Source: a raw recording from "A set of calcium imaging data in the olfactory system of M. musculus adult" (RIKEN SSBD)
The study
The authors use in vivo two-photon GCaMP imaging of sensory neurons, their axon terminals in olfactory bulb glomeruli, and mitral/tufted cells, comparing activity during nasal airflow and during odors at several dilutions.

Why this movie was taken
It is one trial of a concentration series with acetophenone and guaiacol mixtures and blanks, not chosen for what it shows. A tracheotomized mouse expresses GCaMP3 (brighter when calcium rises) in mitral/tufted cells; that these are dendrites in glomeruli is inferred. Odor: mixture containing acetophenone, 1:8100 (from the file label; proportions unknown). Artificial sniffing, one cycle per 0.6 s (inferred). Odor time was not recorded; onset near 55 s is an estimate from sampled trials of the series. Both panels show the same 509 x 24 µm strip, 0.66 µm per pixel. Top: fluorescence, gray, fixed contrast. Bottom: dF/F against the 48-53 s mean, blurred 4 µm: black no change, red +30%, yellow +80%, white +150% or more, blue -25%, cyan -50%. Each of 207 frames averages 3 scans, 0.106 s apart, 48.0 to 69.8 s of a 73 s recording. No motion or bleaching correction; detector offset not subtracted.

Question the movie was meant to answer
Does mitral/tufted calcium change during this odor trial, and if so where, when and in which direction?

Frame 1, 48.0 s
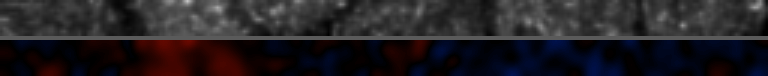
Mitral and tufted cells, the output neurons of the olfactory bulb, probably supply the glowing patches in this thin strip with their apical dendritic tufts. In the mouse, each glomerulus gathers axons of sensory neurons expressing one odorant receptor. Their glutamate excites the tufts, directly and through external tufted cells, while periglomerular and short-axon cells inhibit the tufts and the incoming terminals. A tuft's calcium can therefore rise or fall when odor arrives. GCaMP3 reports this indirectly and smooths over individual spikes. Because the mouse breathes through a tracheotomy, artificial sniffs set the nasal airflow, which can itself drive some sensory neurons mechanically. The trial asks what a dilute acetophenone-containing mixture adds to that background.

Odor is probably still about 7 s away, so this is ongoing activity. GCaMP3 fills several speckled territories, separated by dark gaps that may be vessels or glomerular borders. One territory, roughly 70 µm across and so about glomerulus-sized (median effective diameter about 78 µm in the mouse, PMC12686850), sits only about 7-10% above its own baseline mean, while its neighbors stay near or slightly below theirs. A shared calcium rise in one glomerulus's tufts, spontaneous or airflow-driven, would fit, but one frame cannot separate these, or exclude slight tissue movement.

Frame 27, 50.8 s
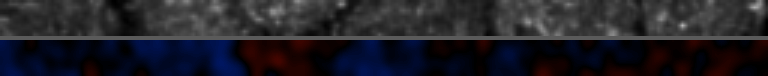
The mitral and tufted tufts are already following the artificial sniff before any odor. Calcium in each territory rises and falls about once per 0.6 s, and each glomerulus keeps its own place in that cycle. The territory that was high at 48.0 s fell below its mean within about 0.4 s, while the adjoining one rose. The territory two along peaks with the first, the next one, across a narrow gap, follows about 0.1 s later, and the far-end territory peaks with the adjoining one, roughly half a cycle away. All swings stay within about 10% of the mean.

Since the changes respect territory borders while the fine puncta stay in place, and neighbors swing in opposite directions, tissue movement is an unlikely main cause. Tufts in one glomerulus share sensory input and are coupled by gap junctions and external tufted cells, so bursts common to one glomerulus are expected. Airflow probably paces them by driving sensory neurons at least partly mechanically, as reported in other odor-free recordings (PMC7378796). Because this period helps define the baseline, dips may simply be lulls between bursts rather than active inhibition.

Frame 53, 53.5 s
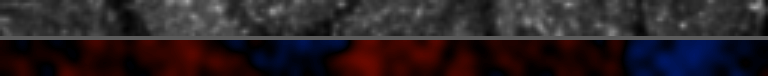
Before odor, the mitral and tufted tufts keep oscillating around baseline with a fixed phase relation. The bright territory beside the wide dark gap and the territory two along are high together at 51.2, 51.7 and 53.5 s, when the one between them is low, and the order reverses at 52.1 and 52.6 s. The far-end territory tends to follow the one between. The remaining territory, across the narrow gap, lags the territory two along by about 0.1 s: it is low at 52.1 s, rising by 52.3 s, and highest near 53.1 s, just after the others peak.

The same order returns every 0.6 s, one sniff cycle. Airflow probably drives sensory input at glomerulus-specific phases, perhaps shaped by inhibition. Opposite swings in neighbors argue against a uniform focus shift, though sniff-locked tissue movement could still contribute. Swings stay within about 10%, and no sustained odor-like change has appeared.

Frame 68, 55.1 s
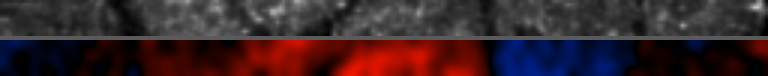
The tufts of two adjacent glomerulus-sized territories have probably begun to receive added excitation. Up to 54.8 s the old phase relation held: the bright territory beside the wide gap and the one two along rose at 54.0 s and fell at 54.3 s, while the one between did the opposite. By 55.1 s that opposition has broken. The between territory goes from about -6% to +17% in about 0.3 s, still rising when its usual burst should be ending, while its farther neighbor jumps from about -4% to +20% in 0.1 s. Both clearly exceed their earlier swings of about 10%. Puncta stay in place and neighbors differ, so a uniform focus shift is unlikely.

The timing suits the estimated odor onset: odor-driven sensory neurons could be releasing more glutamate into these two glomeruli. One unusually strong sniff-driven burst remains possible until the rise persists or repeats. The next territory is below baseline, but it dipped similarly at 54.6 s, so inhibition by odor cannot yet be claimed.

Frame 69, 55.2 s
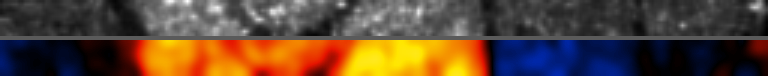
The tufts of three adjacent glomerulus-sized territories are now strongly and almost synchronously excited. In about 0.1 s, calcium in the bright territory beside the wide gap goes from about 6% above its mean to roughly 55%, the between territory reaches about 45%, and the one two along climbs from about 20% to about 70%. All far exceed the pre-odor swings of about 10%. Switching to the blank lifts only the first and third of these, later and to no more than about 25-35%, so an ordinary sniff or the switch itself is unlikely and odor-driven sensory input is the best explanation, though persistence is still untested.

The rise stops sharply at the narrow dark gap beyond the third territory, as expected if each glomerulus follows its own receptor's input. Such a border also argues against a focus shift. GCaMP3 is a slow filter, taking about 0.2 s to half-rise during a spike train in cortical neurons (PMC3465963), so the slight lead of the third and between territories could reflect earlier or simply stronger input. The neighbor across the gap is near -11%, at the bottom of its earlier range, so inhibition remains unproven.

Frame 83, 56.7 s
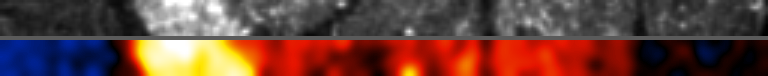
The odor-excited tufts now separate in time, so the three glomeruli share an onset but not a time course. The territory beside the wide gap peaks near 55.4 s at about +105%, falls to roughly 20-25% by 56.1 s, then surges to about 120% by 56.7 s. The one two along peaks later, near 55.6 s at about +140%, and sinks steadily to about 20% without a second surge, apart from one bright punctum: it answers the first odor sniff and little after. The one between bursts with each sniff, to about 65% at 55.8 s and 55% at 56.4 s, falling to 20-25% in between. These repeated, large excitations make a single sniff burst unlikely. Weakening input or local inhibition could end the third territory's response, with slow calcium clearance and GCaMP3 decay prolonging the fall.

The neighbor across the narrow gap dips to about -15% and misses its expected peak while the others are high, then rises to about 12% and 26% on the next sniffs: lateral inhibition and rebound, or excitation arriving late. The dim territory beyond the wide gap sinks to about -10% from 55.4 s and loses its sniff ripple. The same drop accompanies odor in the stronger acetophenone trial and a guaiacol trial but not in the blank, so suppression is more likely than axial drift.

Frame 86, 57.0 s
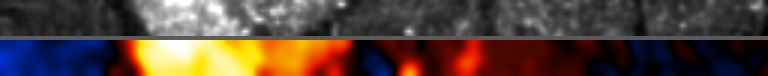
The tufts of the "between" glomerulus are firing their next sniff-timed burst while those of its farther neighbor fall silent. Between-territory calcium dips to about 20% at 56.8 s, then climbs to about 55% by 57.0 s, 0.6 s after its burst at 56.4 s. Over the same 0.3 s its neighbor sinks from about 22% to 8%, slightly below baseline along the shared border. This continues a smooth fall under way since 55.7 s, with no ripple of its own, so it is an ending response rather than alternation between the two. Inhibition could hasten it; loss of sensory input would suffice.

The territory beside the wide gap holds near 120%. Two spots in the sinking territory stay near 35-55%, perhaps dendrites of individual cells that are still firing or clearing calcium slowly.

Across the narrow gap, calcium falls from about 26% to 6% as its part of the cycle ends. Its peak at 56.7 s was more than twice any pre-odor swing there, so some odor effect, late excitation or rebound, is likely. The dim territory remains suppressed, near -10%.

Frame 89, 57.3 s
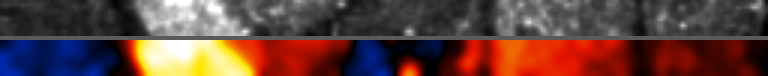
The tufts across the narrow gap are now excited, as the between glomerulus ends its brief burst. The between territory drops from about 55% to 20% in 0.3 s, close to the pace of GCaMP3's own decay (half-decay near 0.2 s in cortical neurons, PMC3465963), so its input has probably largely paused between sniffs. Meanwhile its neighbor across the narrow gap climbs from about 6% to 30%, and to about 40% nearest the gap. The far-end territory follows about 0.1 s later, from slightly below baseline to about 12%.

The rise across the gap comes about 0.6 s after the one at 56.7 s, as sniff-timed input would predict. It is about three times the pre-odor swing there, so a late-phase odor response is plausible, although rebound from inhibition remains possible. The far-end rise is nearly twice its earlier maximum of about 7%, the first hint that this glomerulus responds weakly too.

The territory beside the wide gap stays near 120%, perhaps because successive inputs outpace calcium clearance. The sunken territory stays near or slightly below baseline apart from its two persistent spots, and the dim one remains suppressed.

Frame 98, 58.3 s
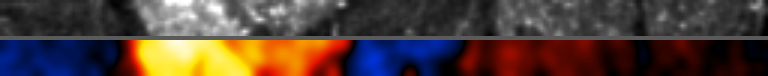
The between glomerulus and the one across the narrow gap fire alternately within each sniff. Between-territory tufts peak near 50-60% at 57.6 s and again at 58.2-58.3 s, after the 57.0 s burst. Tufts across the gap peak near 30-35% at 57.3 and 57.9 s, following 56.7 s. That 0.6 s spacing strongly supports sniff-timed input at glomerulus-specific phases, and repeated peaks make a one-off rebound unlikely across the gap.

The sunken territory instead goes from near baseline to about -10%, and to -20% locally, with no upswing over more than a sniff, and its bright punctum fades from about 40% to near 5%. Inhibition would explain this, but so would loss of its airflow-driven input, because baseline includes that activity. In other mice, suppressed mitral/tufted calcium was nearly always accompanied by reduced glutamate input to the same glomerulus (PMC8059884), which favors lost input.

The territory beside the wide gap sags slowly but stays above 100%. A sniff ripple of about 10-15% survives on top, as large as before odor, so the sensor is not fully saturated; near-continuous firing or slow calcium clearance probably keeps it high. The dim territory remains suppressed, near -9%, without its earlier ripple.

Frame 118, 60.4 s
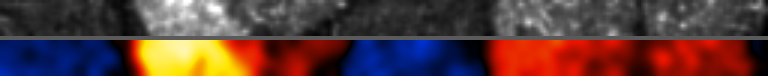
The glomeruli have settled into a repeating, sniff-paced pattern. Tufts of the between glomerulus are high near 58.3 s (about 50-55%) and 60.1 s (about 50%), when those across the narrow gap are low, and the order is reversed at 58.6 and 60.4 s. The between territory now sinks to about 15% between sniffs, a little deeper than the 20% at 57.3 s, so its tonic excitation is probably waning while each sniff still drives it. The far-end territory reaches about 20% each sniff at 59.2 and 60.4 s, well beyond its pre-odor swing of about 7%, so it too gives a weak, late-phase odor response.

The territory beside the wide gap declines slowly, consistent with gradual adaptation, and its ripple grows to about 20-25%, swinging between 80 and 105%. It now peaks with the far-end territory, about half a cycle away from its pre-odor phase, so odor has changed when its tufts fire as well as how much. In the blank its phase stays put.

The sunken territory stays near -10 to -15%, easing briefly at 60.0 s, and its last punctum has gone. Sniffs still drive its neighbors, so a general loss of airflow cannot explain this; local inhibition or adaptation of its own receptor input can. The dim territory also remains low.

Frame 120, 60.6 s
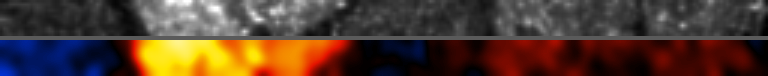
The next sniff is re-exciting the between glomerulus, and the suppressed glomerulus beside it is partly released at the same moment. Between-territory calcium climbs from about 15% to 40% and then 50% in roughly 0.2 s, matching its earlier bursts, so sniff-timed input is still strong even though its tonic excitation has probably waned. Tufts across the narrow gap fall from about 27% to 10%, and the far-end territory falls with them from about 21% to 9%, as their phase of the cycle ends.

The sunken territory rises from about -12% to baseline, one sniff after its easing at 60.0 s. It therefore probably still receives some rhythmic drive, so its airflow-driven input is not wholly lost. Before odor it opposed the between territory; now the two rise together. The third keeps nearly its own pre-odor place in the cycle, while the between one's burst has shifted by about a third of a cycle, so the change in timing lies mainly in the between glomerulus. Rising together argues against instantaneous inhibition between them, though delayed inhibition remains possible.

The territory beside the wide gap is in the falling part of its own sniff ripple, from about 96% to 83%, and the dim one remains suppressed.

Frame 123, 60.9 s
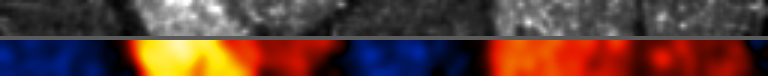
The sniff cycle now passes its excitation from the between glomerulus to the one across the narrow gap, then to the far-end one. Between-territory tufts fall from about 50% to 20% in 0.3 s as their input pauses. Calcium across the gap rises mainly between 60.7 and 60.8 s, from about 15% to 30%, and reaches about 40-50% nearest the gap. The far-end territory follows roughly 0.1 s later, reaching about 20%, with one punctum near 30%. The same order and lag appeared at 57.3 s, six sniffs earlier, so each glomerulus's phase is stable. The late-phase responses across the gap and at the far end have not adapted and may be slightly stronger.

The sunken territory's release was brief: it slips back to about -10%, again in step with the between territory. Its fall begins by 60.7 s, before the main rise across the gap, so excitation there probably did not trigger it. Ebbing sniff input is simpler, though inhibition from elsewhere remains possible.

The glomerulus beside the wide gap dips to about 70% at 60.7 s and recovers to about 90%, rising with the far-end one on the late part of the sniff, and the dim one remains suppressed.

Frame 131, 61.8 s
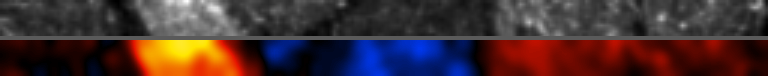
The between glomerulus loses a sniff-timed burst, an early sign that the odor response is ending. Its tufts burst on schedule at 61.2 s, but only to about 35%, and calcium then drops through baseline to about -5% by 61.8 s, when the next burst was due. Tufts across the narrow gap still cycle, dipping at 61.2 s, rising to about 40% at 61.4-61.5 s, their highest so far, and falling again by 61.8 s, so airflow has not stopped. Odor ending is the likeliest cause, about 6 s after onset, since other changes cluster here; adaptation, inhibition or a delayed burst cannot yet be excluded.

The sunken territory eases to about -3% at 61.2 s, then deepens to about -15% with no easing at 61.8 s.

The dim territory's tufts recover instead, from about -10% to near baseline by 61.4 s and marginally above it by 61.8 s. Recovery within a few tenths of a second, with its sniff ripple reappearing, argues against steady axial drift and fits release from inhibition or returning background input. The glomerulus beside the wide gap slips from about 80% to 60%, so its excitation outlasts the change.

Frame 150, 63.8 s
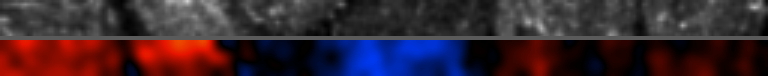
The odor-driven excitation of the mitral and tufted tufts is collapsing, glomerulus by glomerulus. Tufts across the narrow gap fire one last strong burst, to about 37% at 62.1 s, then weaker ones of about 20% and 15%, each sniff ending near baseline. The between glomerulus dips to about -10% at 62.1 s, then recovers only to about 10-15% from 62.4 s and is slightly below baseline at 63.8 s, as expected if odor has left. Far-end tufts do the reverse: they reach their strongest response of the trial, about 25%, at 62.2 s and keep cycling near 20% at 62.8 and 63.5 s, so airflow persists and this glomerulus outlasts its neighbors, through slow sensory offset or release from inhibition.

The glomerulus beside the wide gap drops from about 60% to 20%, and ripples as it falls: high at 62.8 and 63.4 s, lower at 63.1 and 63.8 s. Its calcium is probably clearing between weakening sniff inputs, including any slow sensory offset.

The dim glomerulus oscillates oppositely and overshoots to about 18%, with a ripple larger than before odor, suggesting disinhibited or rebound airflow activity. The sunken one stays near -16% without any ripple, so its suppression outlasts its neighbors' excitation.

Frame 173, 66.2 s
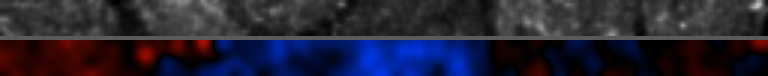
The mitral and tufted tufts are returning to sniff-paced activity as the last odor excitation clears, though not to their pre-odor pattern. The glomerulus beside the wide gap falls in steps: about 28% at 64.6 s, under 10% at 65.0 s, 12% at 65.8 s, then patchily near baseline by 66.2 s. The repeated pauses fit weakening sniff input on top of slow calcium clearance.

The between and far-end tufts rise and fall nearly with it, while the dim glomerulus does the opposite and the one across the narrow gap opposes the between one. The opposed states at 64.6 and 65.0 s recur at 65.8 and 66.2 s, two sniffs later. Before odor, the glomerulus beside the wide gap opposed the between one, so odor has probably left its timing shifted, through adaptation or altered inhibition, while the between one is drifting back toward its own pre-odor phase.

Tufts across the gap now swing between near baseline and about -10%, and the sunken glomerulus holds near -17% with no measurable ripple. Lingering inhibition or adapted airflow input could explain both. The dim glomerulus stays above baseline with a strong sniff ripple, which argues against uniform bleaching.

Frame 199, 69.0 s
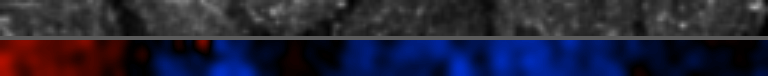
The mitral and tufted tufts are settling into weak ongoing activity, but their balance across glomeruli still differs from before odor. The glomerulus beside the wide gap ends its long response: a patchy residue of about 10-15% lasts to 67.6 s, then most tufts fall to about -5% by 68.0 s, leaving one bright punctum, perhaps a single dendrite clearing calcium slowly.

The sunken glomerulus begins to recover, from about -16% until 68.3 s to about -10% at 68.5 and 69.0 s. Waning inhibition or returning airflow input would fit. Tufts across the narrow gap now dip further, to about -11 to -13% at 67.2, 67.7 and 68.9 s, with returns toward baseline such as 68.0 s, so rhythmic input persists around a lowered mean.

The dim glomerulus swings between about 2% and 18% once per sniff, peaking near 68.6 s. Activity this high some 6 s after the responses waned makes a brief rebound unlikely. Lasting disinhibition is possible, but the blank trial also drifts up about 5% here with a growing ripple, so only part of the elevation can be credited to odor.

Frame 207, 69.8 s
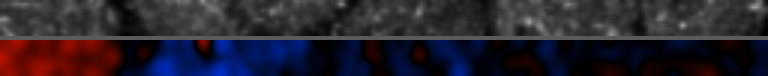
The mitral and tufted tufts again show a clear sniff rhythm, and part of the pre-odor phase pattern returns. Calcium in the dim glomerulus swings through one full 0.6 s cycle, from about 15% at 69.1 s to 3% at 69.4 s and 17% at 69.7 s, so much of its variation is probably airflow drive on a raised mean. The between and far-end tufts do the opposite, reaching about 5% near 69.4 s.

The sunken glomerulus now ripples too, rising from about -11% to -5% at 69.1 s and to baseline at 69.7 s, when the between one is low. That restores their pre-odor opposition, as expected if its airflow input is returning or inhibition is waning. Tufts across the narrow gap climb from about -12% at 69.5 s to near baseline, about 0.1 s after the sunken one, as before odor.

The glomerulus beside the wide gap, the longest responder, stays near -3 to -9% with only about half its pre-odor ripple, apart from its persistent punctum, and that ripple still peaks with the between glomerulus instead of opposing it. Lingering adaptation or inhibition could explain this, so recovery remains incomplete.

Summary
Mitral and tufted tufts in each glomerulus sum sensory input with local inhibition, and GCaMP3 reports their calcium. Before odor (48.0-54.8 s), the glomerulus-sized territories rose and fell once per 0.6 s sniff, within about 10%, each at its own phase. Near 55.1-55.2 s, three adjacent territories rose almost together, then diverged. The one beside the wide gap reached about 120% and swung between 70 and 120% until 61.3 s. The between one burst with every sniff until 61.2 s. The third peaked at about 140% near 55.6 s, answered little after the first sniff, and fell below baseline from about 57.5 s. Tufts across the narrow gap dipped first, then fired late in each sniff, in alternation with the between glomerulus; far-end tufts followed weakly, peaking at about 25% at 62.2 s. The dim territory fell about 10% and lost its ripple from about 55.4 to 61.2 s, and later overshot. Excitation collapsed between 61.2 and 66 s, probably because odor ended. By 69.8 s some earlier phase opposition had returned, but the longest responder remained below baseline.

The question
Yes: calcium changes in both directions. Increases are clear: three adjacent glomeruli at 55.2 s, two still strongly active at 58.3 s, and one at 61.8 s. A weaker, sniff-timed increase appears across the narrow gap, and a smaller one at the far end that also exceeds its pre-odor range of about 7%. Decreases are clear in the dim territory (55.4-61.2 s) and in the third responder from about 57.5 s, and brief across the narrow gap at 55.2-55.9 s. Odor is the likely cause: the blank trial gives only small transient rises, up to about 35%, in the third territory and the one beside the gap, with no sustained suppression, and the dim territory falls in the same way in two other odor trials. Those blank rises could reflect the air switch or residual odor. Odor times were not recorded, and whether decreases reflect active inhibition or lost airflow drive is unresolved.

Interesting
1. The third responder switches from the largest excitation to suppression lasting about 12 s, losing nearly all sniff ripple after 61.8 s. Local inhibition or reduced sensory input could do this; elsewhere, suppressed mitral/tufted calcium usually comes with reduced glutamate input (PMC8059884). The sequence is clear, the cause uncertain. Imaging the sensory terminals in the same glomerulus, with and without GABA receptor blockade, would separate them.

2. Sniff phase is specific to each glomerulus and altered by odor: the between one shifts by about a third of a cycle, and the one beside the wide gap by half a cycle, while the far-end one keeps its phase. In the blank the phases stay fixed. Timing could therefore carry odor information. I am fairly confident of the shift in this trial; repeats aligned to recorded airflow, at several sniff rates, would test whether it identifies the odor.

3. After odor, the dim glomerulus is raised with a larger ripple while the longest responder falls below baseline, suggesting lasting network rebalancing. Confidence is low: the blank's dim territory also drifts up by about 5% late on. Repeated trials with longer recordings and a calcium-insensitive reference dye would show whether it reproduces and how long it lasts.

